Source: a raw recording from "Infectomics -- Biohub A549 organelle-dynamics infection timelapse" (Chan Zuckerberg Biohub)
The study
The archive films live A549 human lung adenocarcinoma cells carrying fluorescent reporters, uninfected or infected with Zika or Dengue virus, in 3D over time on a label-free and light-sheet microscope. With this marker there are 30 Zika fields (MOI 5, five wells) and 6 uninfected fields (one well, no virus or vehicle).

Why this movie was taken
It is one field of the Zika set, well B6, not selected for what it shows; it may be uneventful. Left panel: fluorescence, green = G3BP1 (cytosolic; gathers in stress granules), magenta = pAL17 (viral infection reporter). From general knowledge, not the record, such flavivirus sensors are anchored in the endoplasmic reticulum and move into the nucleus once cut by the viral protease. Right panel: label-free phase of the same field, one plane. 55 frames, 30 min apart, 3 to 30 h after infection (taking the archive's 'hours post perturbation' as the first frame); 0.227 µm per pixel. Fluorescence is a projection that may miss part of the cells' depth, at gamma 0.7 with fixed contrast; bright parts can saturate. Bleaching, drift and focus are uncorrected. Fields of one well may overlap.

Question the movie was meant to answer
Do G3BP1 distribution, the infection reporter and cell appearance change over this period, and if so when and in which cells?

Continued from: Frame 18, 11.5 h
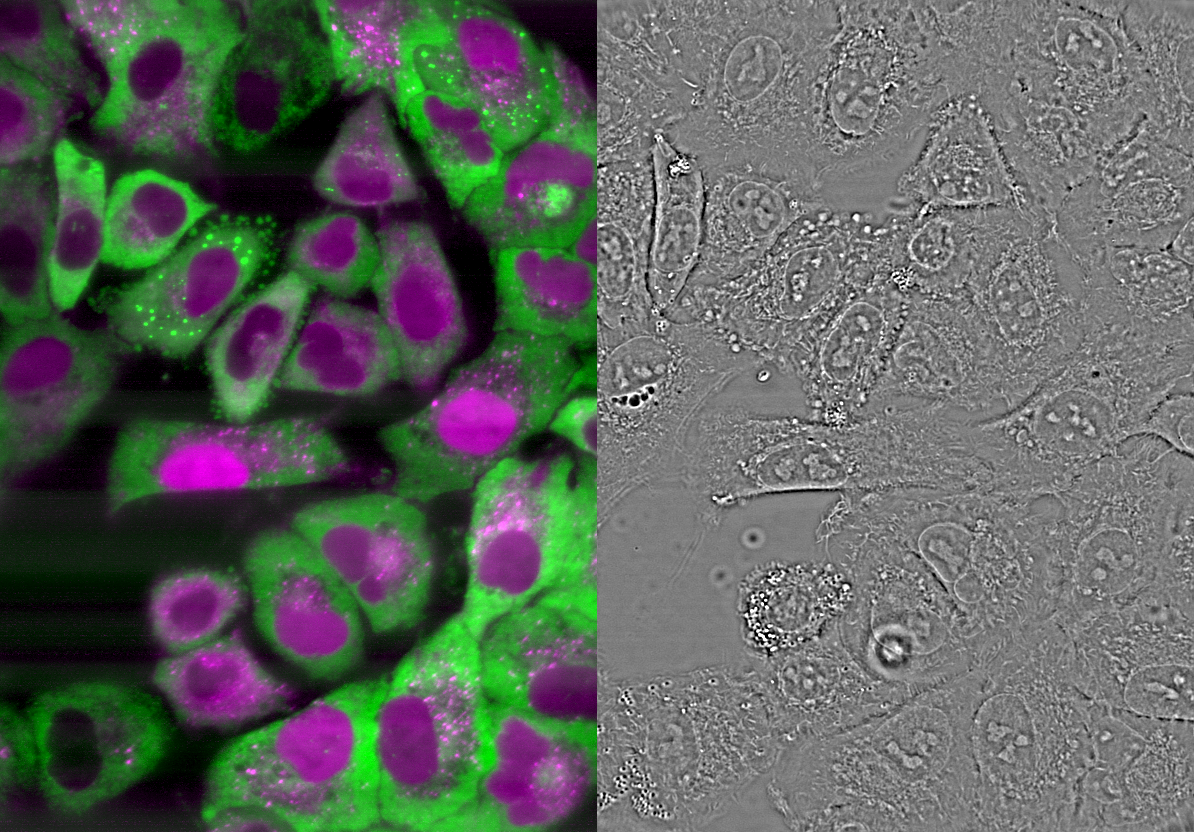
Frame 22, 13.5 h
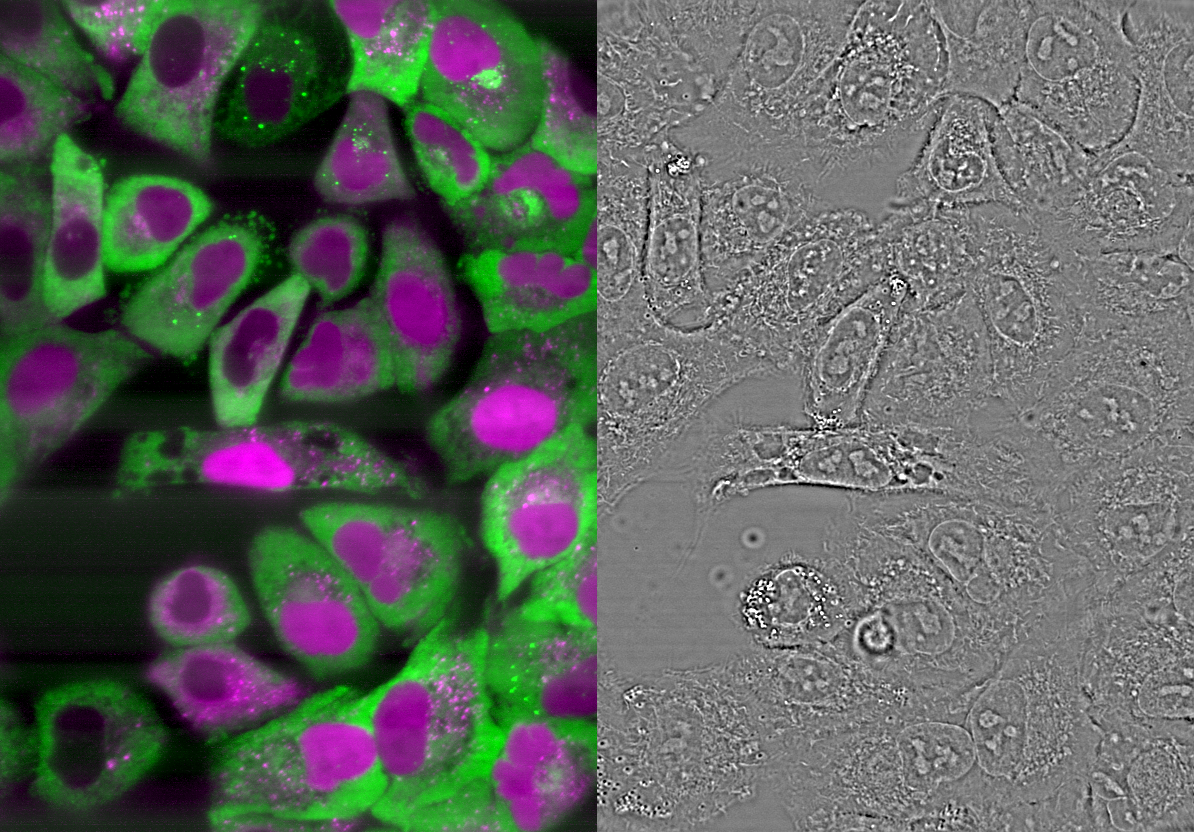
The tapering cell, the first to fill its nucleus with reporter, now vacuolates. Its cytoplasm is largely continuous until 13.0 h, when phase shows coarser structures around the nucleus; by 13.5 h, large G3BP1-free cavities open on both sides, matched by vacuoles in phase. In other work Zika drives extensive ER-derived vacuolation (PMC6971992), so this is probably a cytopathic step, though swollen endosomes could look alike. The cell remains attached, without obvious stress granules.

Reporter release is now widespread rather than confined to the first two cells. The paired cells below, the bright cells low in the cluster, the upper-right cells and the bright-G3BP1 cell below the broad cell all have nuclei two- to sixfold brighter in reporter than their cytoplasm. In the low-G3BP1 cell at the top, total reporter is faint but its cytoplasmic haze has emptied into the nucleus; it gains scattered G3BP1 foci by 12.5 h. The narrow cell remains reporter-poor in its nucleus.

Condensation stays transient in the central cell, which loses most foci by 13.5 h although its nuclear reporter stays raised. In the upper-right cell, small foci give way to a juxtanuclear G3BP1 clump by 12.5 h, perhaps coalesced granules, an aggregate or G3BP1 at viral replication sites.

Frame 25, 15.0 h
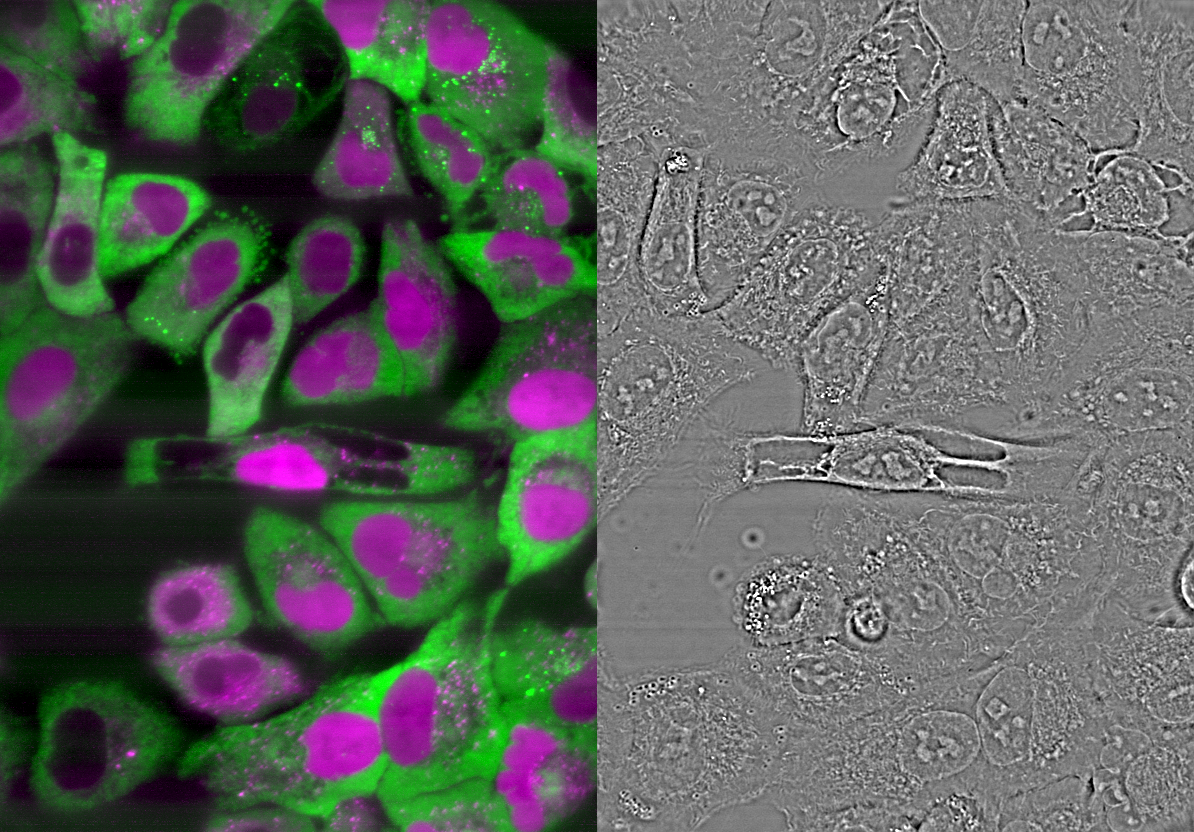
Vacuolation now consumes much of the tapering cell. Its separate cavities enlarge and probably fuse, becoming long G3BP1-free chambers on both sides of the nucleus by 14.5-15.0 h, with cytosol confined to thin rims, strands and the far ends. The nucleus keeps its bright reporter and phase outline, so the cell has not lysed. This strengthens the cytopathic reading, although the membrane source remains unknown.

Two more cells follow: the low-G3BP1 cell at the top and the upper-right daughter with the curved nucleus develop large phase vacuoles around their nuclei by 14.5 h, with G3BP1 foci in the remaining cytosol. Both are probably infected: the top cell expresses little reporter, but nearly all of it is nuclear, and the daughter's nucleus is about four times brighter than its cytoplasm. Vacuolation so far therefore follows reporter release rather than occurring without it.

Above the second vacuolating cell, a neighbour's juxtanuclear G3BP1 clump breaks into scattered foci by 14.5 h, arguing against a fixed aggregate. The broad cell stays strongly reporter-positive without large vacuoles, so the delay from cleavage to vacuolation differs between cells.

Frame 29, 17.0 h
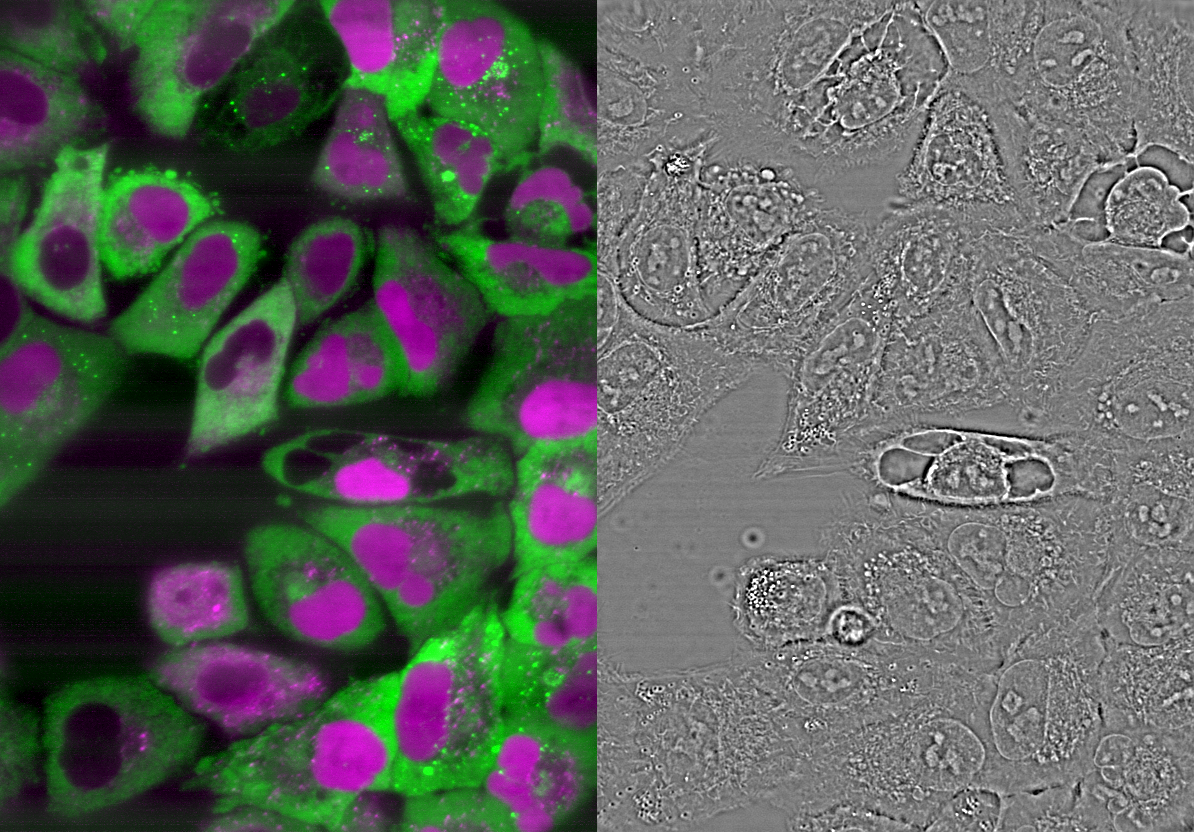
The tapering cell contracts around its vacuoles. Its long arm thins through 16.0 h and is withdrawn by 16.5 h, probably by actomyosin pulling on weakened adhesions, leaving a compact oval cell. The elongated G3BP1-free chambers become rounder at both ends of the nucleus, as fluid-filled compartments would when stretch relaxes. The nucleus retains strong reporter, so the cell is still intact. In the upper-right vacuolating cell, the cavities expand until they nearly encircle the nucleus and its adjoining G3BP1 patch, spanned by thin strands. The broad cell keeps its nuclear reporter without comparable vacuoles.

G3BP1 condenses in further cells, now after their reporter has entered the nucleus. The left-edge cell, smooth at 15.0 h, has scattered foci by 16.5 h, with a nucleus already three- to fourfold brighter than its cytoplasm since 11 h. A bright cell near the bottom gains foci from 16.0 h as its ratio climbs from about 1 at 10 h to 4 by 17.0 h. Both are probably infected, so viral suppression of stress granules, if these are granules, is incomplete. In the upper-left cluster, another cell whose reporter has become nuclear since 10 h blebs abruptly by 17.0 h, with G3BP1 in the blebs, while the central cell loses its own edge blebs, supporting reversible cortical stress there.

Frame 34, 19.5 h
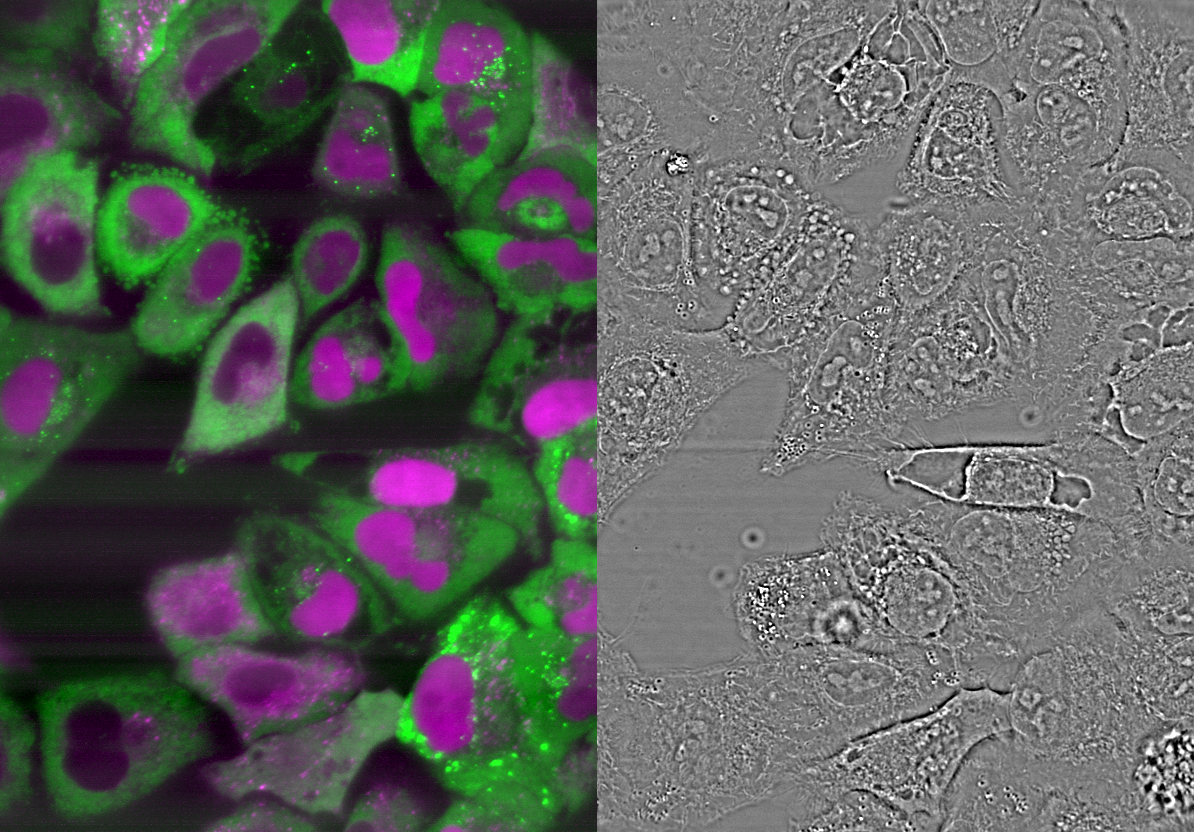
Vacuolation both spreads and reverses, and the first clear death occurs among cells with strong nuclear reporter. A bottom-right cell with a lobed, reporter-filled nucleus at 18.5 h is a dim, heavily blebbed ball by 19.0 h, probably dying.

The broad cell, reporter-positive since about 7.5 h, finally opens small cavities at 18.0 h that are large by 19.5 h, more than 10 h after its cleavage signal. The oval reporter-positive cell of the lower pair forms round vacuoles at 18.0 h, then small G3BP1 foci by 18.5 h as its cytosol dims, so viral suppression of granules is incomplete if these are granules. The upper-right cell's huge cavities instead collapse by 18.0 h and G3BP1 refills its cytoplasm, leaving a ring-like G3BP1 patch in the hollow of its curved nucleus; vacuolation can be reversed. The tapering cell stays vacuolated with intact nuclear reporter, and the central cell blebs again.

Low in the cluster, a cell with strong nuclear reporter at 19.0 h has lost its nuclear outline by 19.5 h: G3BP1 and reporter mix through a paler, angular body that is pulling away from its neighbours. Mixing without emptying fits envelope breakdown at mitotic entry better than rupture, but its fate will decide. Its right-hand neighbour retracts and gains large G3BP1 foci or blebs.

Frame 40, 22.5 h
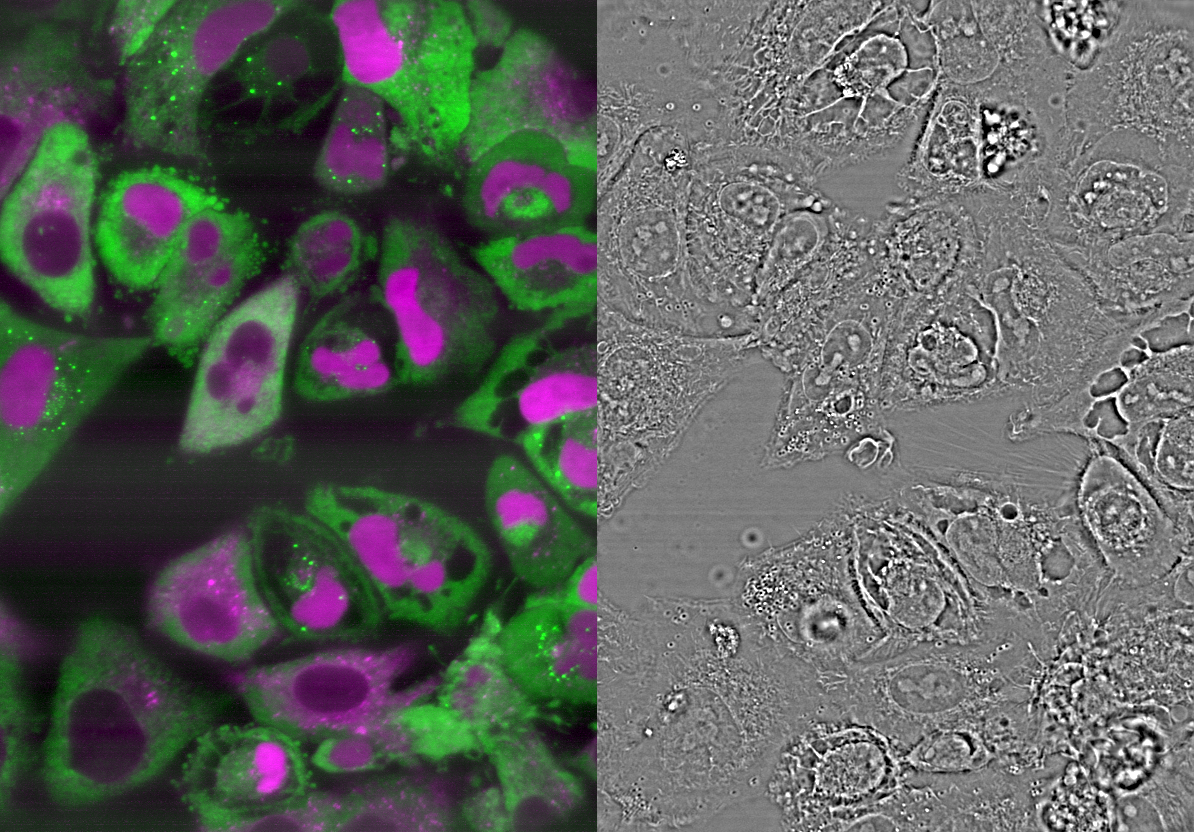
An infected cell divides while others die. The cell that lost its nuclear outline at 19.5 h rounds up by 20.5 h and pinches in two by 21.0 h; its unequal daughters have nuclei with reporter by 22.0 h, and the larger one vacuolates and blebs, so the division looks stressed. Its right-hand neighbour keeps large G3BP1 foci until 21.5 h, then its nucleus breaks up and it is a ragged mass without nuclear reporter by 22.5 h. An upper-right cell with a lobed nucleus shrinks from 21.0 h into a blebbed remnant by 22.0 h.

The tapering cell survives vacuolation. Its cavities shrink as it crawls away, leaving retraction fibres and probably a torn-off tip, and G3BP1 gathers in a patch against its strongly reporter-positive nucleus by 21.5 h. The broad cell keeps its cavities, while the right-hand cell of the lower pair opens round vacuoles by 22.5 h.

The narrow cell repeats its early stress response: G3BP1 foci form at 20.0-20.5 h and are nearly gone by 21.0 h, again with nuclear reporter below the cytoplasm. It then opens one or two small cavities. A second brief, fully reversible episode in the same cell, without cleavage signal, fits stress granules from a cause other than detectable viral protease.

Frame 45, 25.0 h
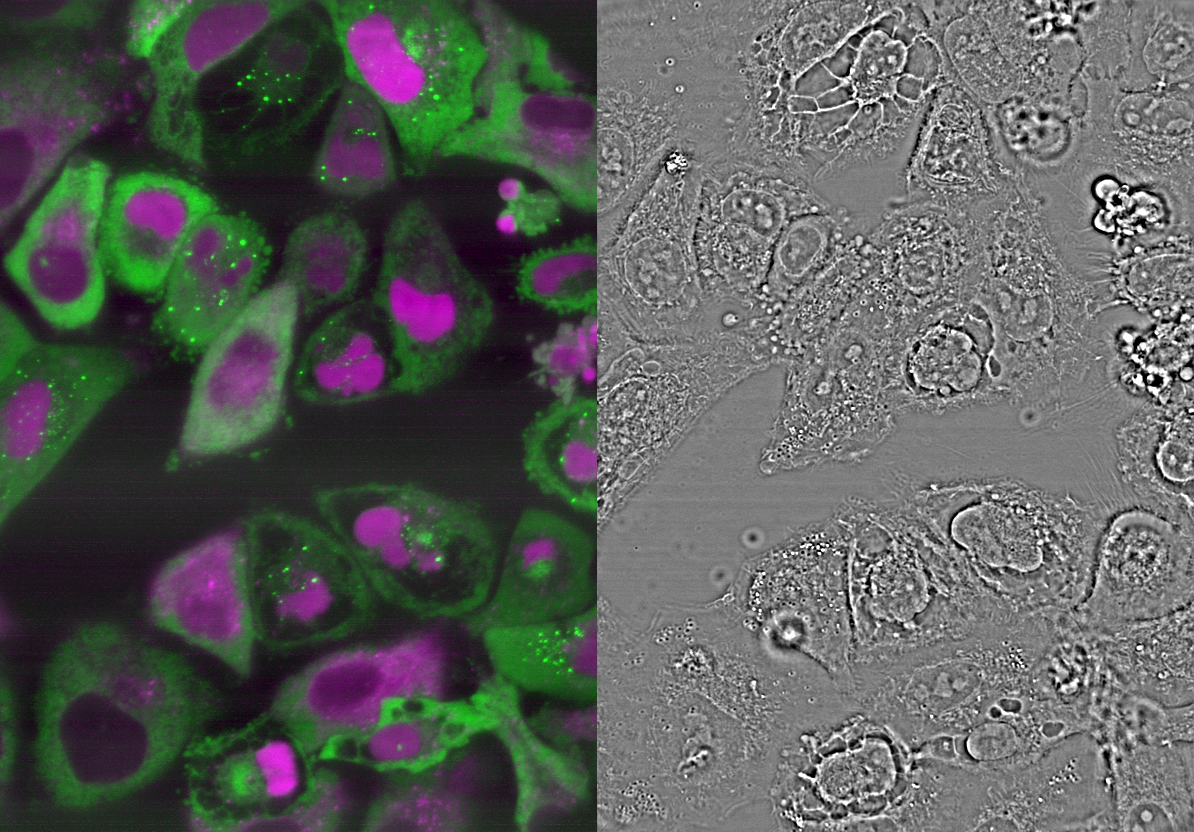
Two long reporter-positive cells die at the right side of the field, probably by apoptosis. The upper one is the daughter whose nucleus curved around a ring-like G3BP1-rich patch and whose vacuoles had collapsed at 18 h; it draws in its borders by 23.0 h and is in pieces by 23.5 h. The lower one is the broad cell, vacuolated since 18.0 h: it retracts at 23.5 h and breaks into reporter-filled spheres by 24.0 h, about 16 h after its reporter entered the nucleus. Spheres that keep reporter through 25.0 h suggest sealed, membrane-bound fragments rather than simple lysis. Viral replication is a plausible cause, but the tapering cell, positive equally early, remains attached, so cleavage does not set an immediate time of death. Its nuclear reporter has fallen by about half since 21.0 h, more than in its neighbour, so reduced synthesis or turnover probably adds to any bleaching.

Vacuolation also diverges: the top low-G3BP1 cell, its scant reporter all nuclear, enlarges its chambers, while the narrow cell loses its cavities and its nuclear reporter starts to rise, a possible late infection.

G3BP1 condenses in the vacuolated right-hand cell of the lower pair by 23.0 h, and the bright top cell gains foci at 24.0 h that largely fade by 25.0 h. The blebbing central-cluster cell also gains foci by 24.0 h. All have reporter-rich nuclei, so viral suppression of stress granules, if these are granules, is incomplete.

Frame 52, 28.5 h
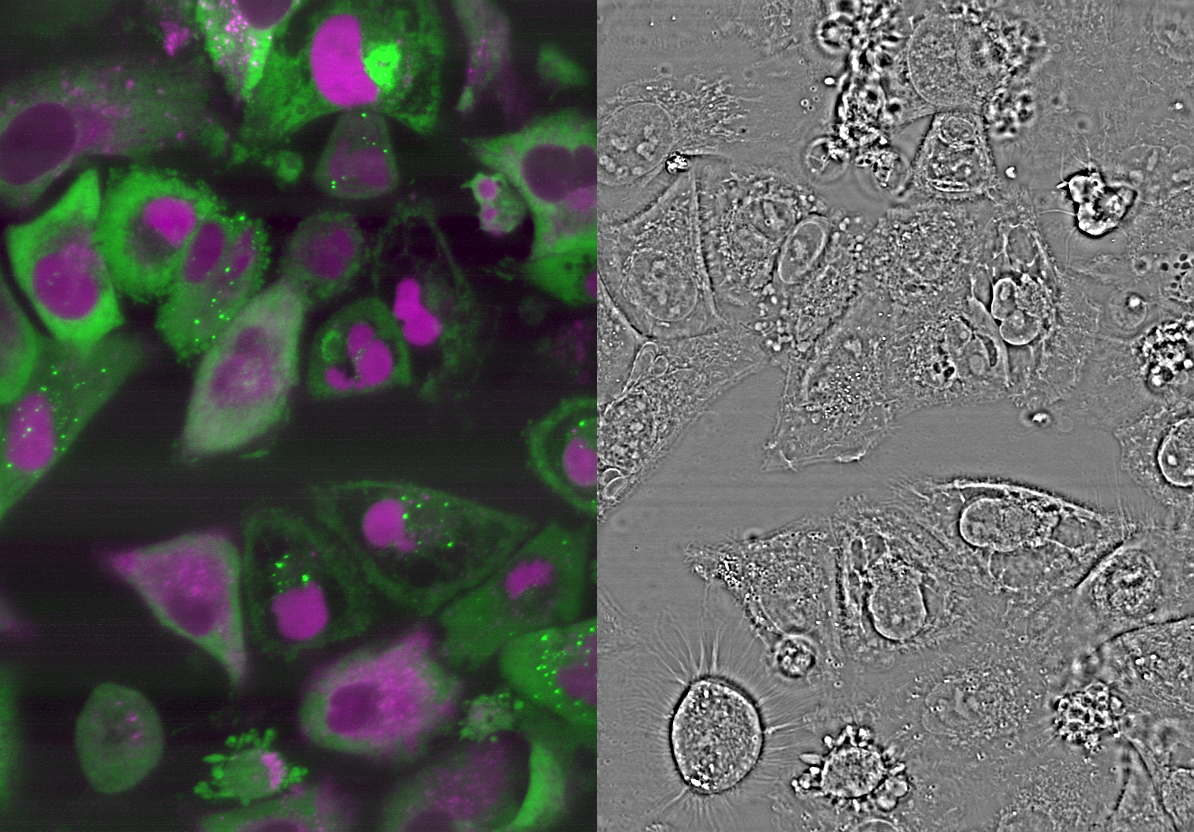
Death takes further vacuolated cells, whatever their total reporter brightness. The low-G3BP1 cell at the top keeps its chambers through 26.0 h, has collapsed by 26.5 h and is a blebbed mass by 27.0 h; its reporter was always scant but nuclear, so low expression hid an infection that ended no better. A vacuolated, reporter-positive cell near the bottom is a remnant by 28.0 h. Its neighbour keeps a bright nucleus until then, but by 28.5 h has blebbed and lost most of that signal, probably as its nucleus breaks down or leaks.

Vacuolation still reverses: in the central cluster, a reporter-positive cell with a lobed nucleus refills with G3BP1 by 27.0 h, while the one to its right opens large cavities on either side of an already constricted nucleus.

The bright top cell gathers G3BP1 into a dense, ring-like patch indenting its nucleus, as two cells that died had done. Zika replication compartments are ring-shaped and sit beside the nucleus (PMC13517270), and G3BP1 collects with viral double-stranded RNA (PMC6613768), so this is more likely a replication compartment than stress granules.

Infection is still spreading or emerging late: the left-hand cluster cell, with reporter level across nucleus and cytoplasm until 22.5 h, now has a nucleus about threefold brighter. The large reporter-poor cell rounds up by 28.5 h with G3BP1 in its former nuclear space and radial retraction fibres, probably entering mitosis.

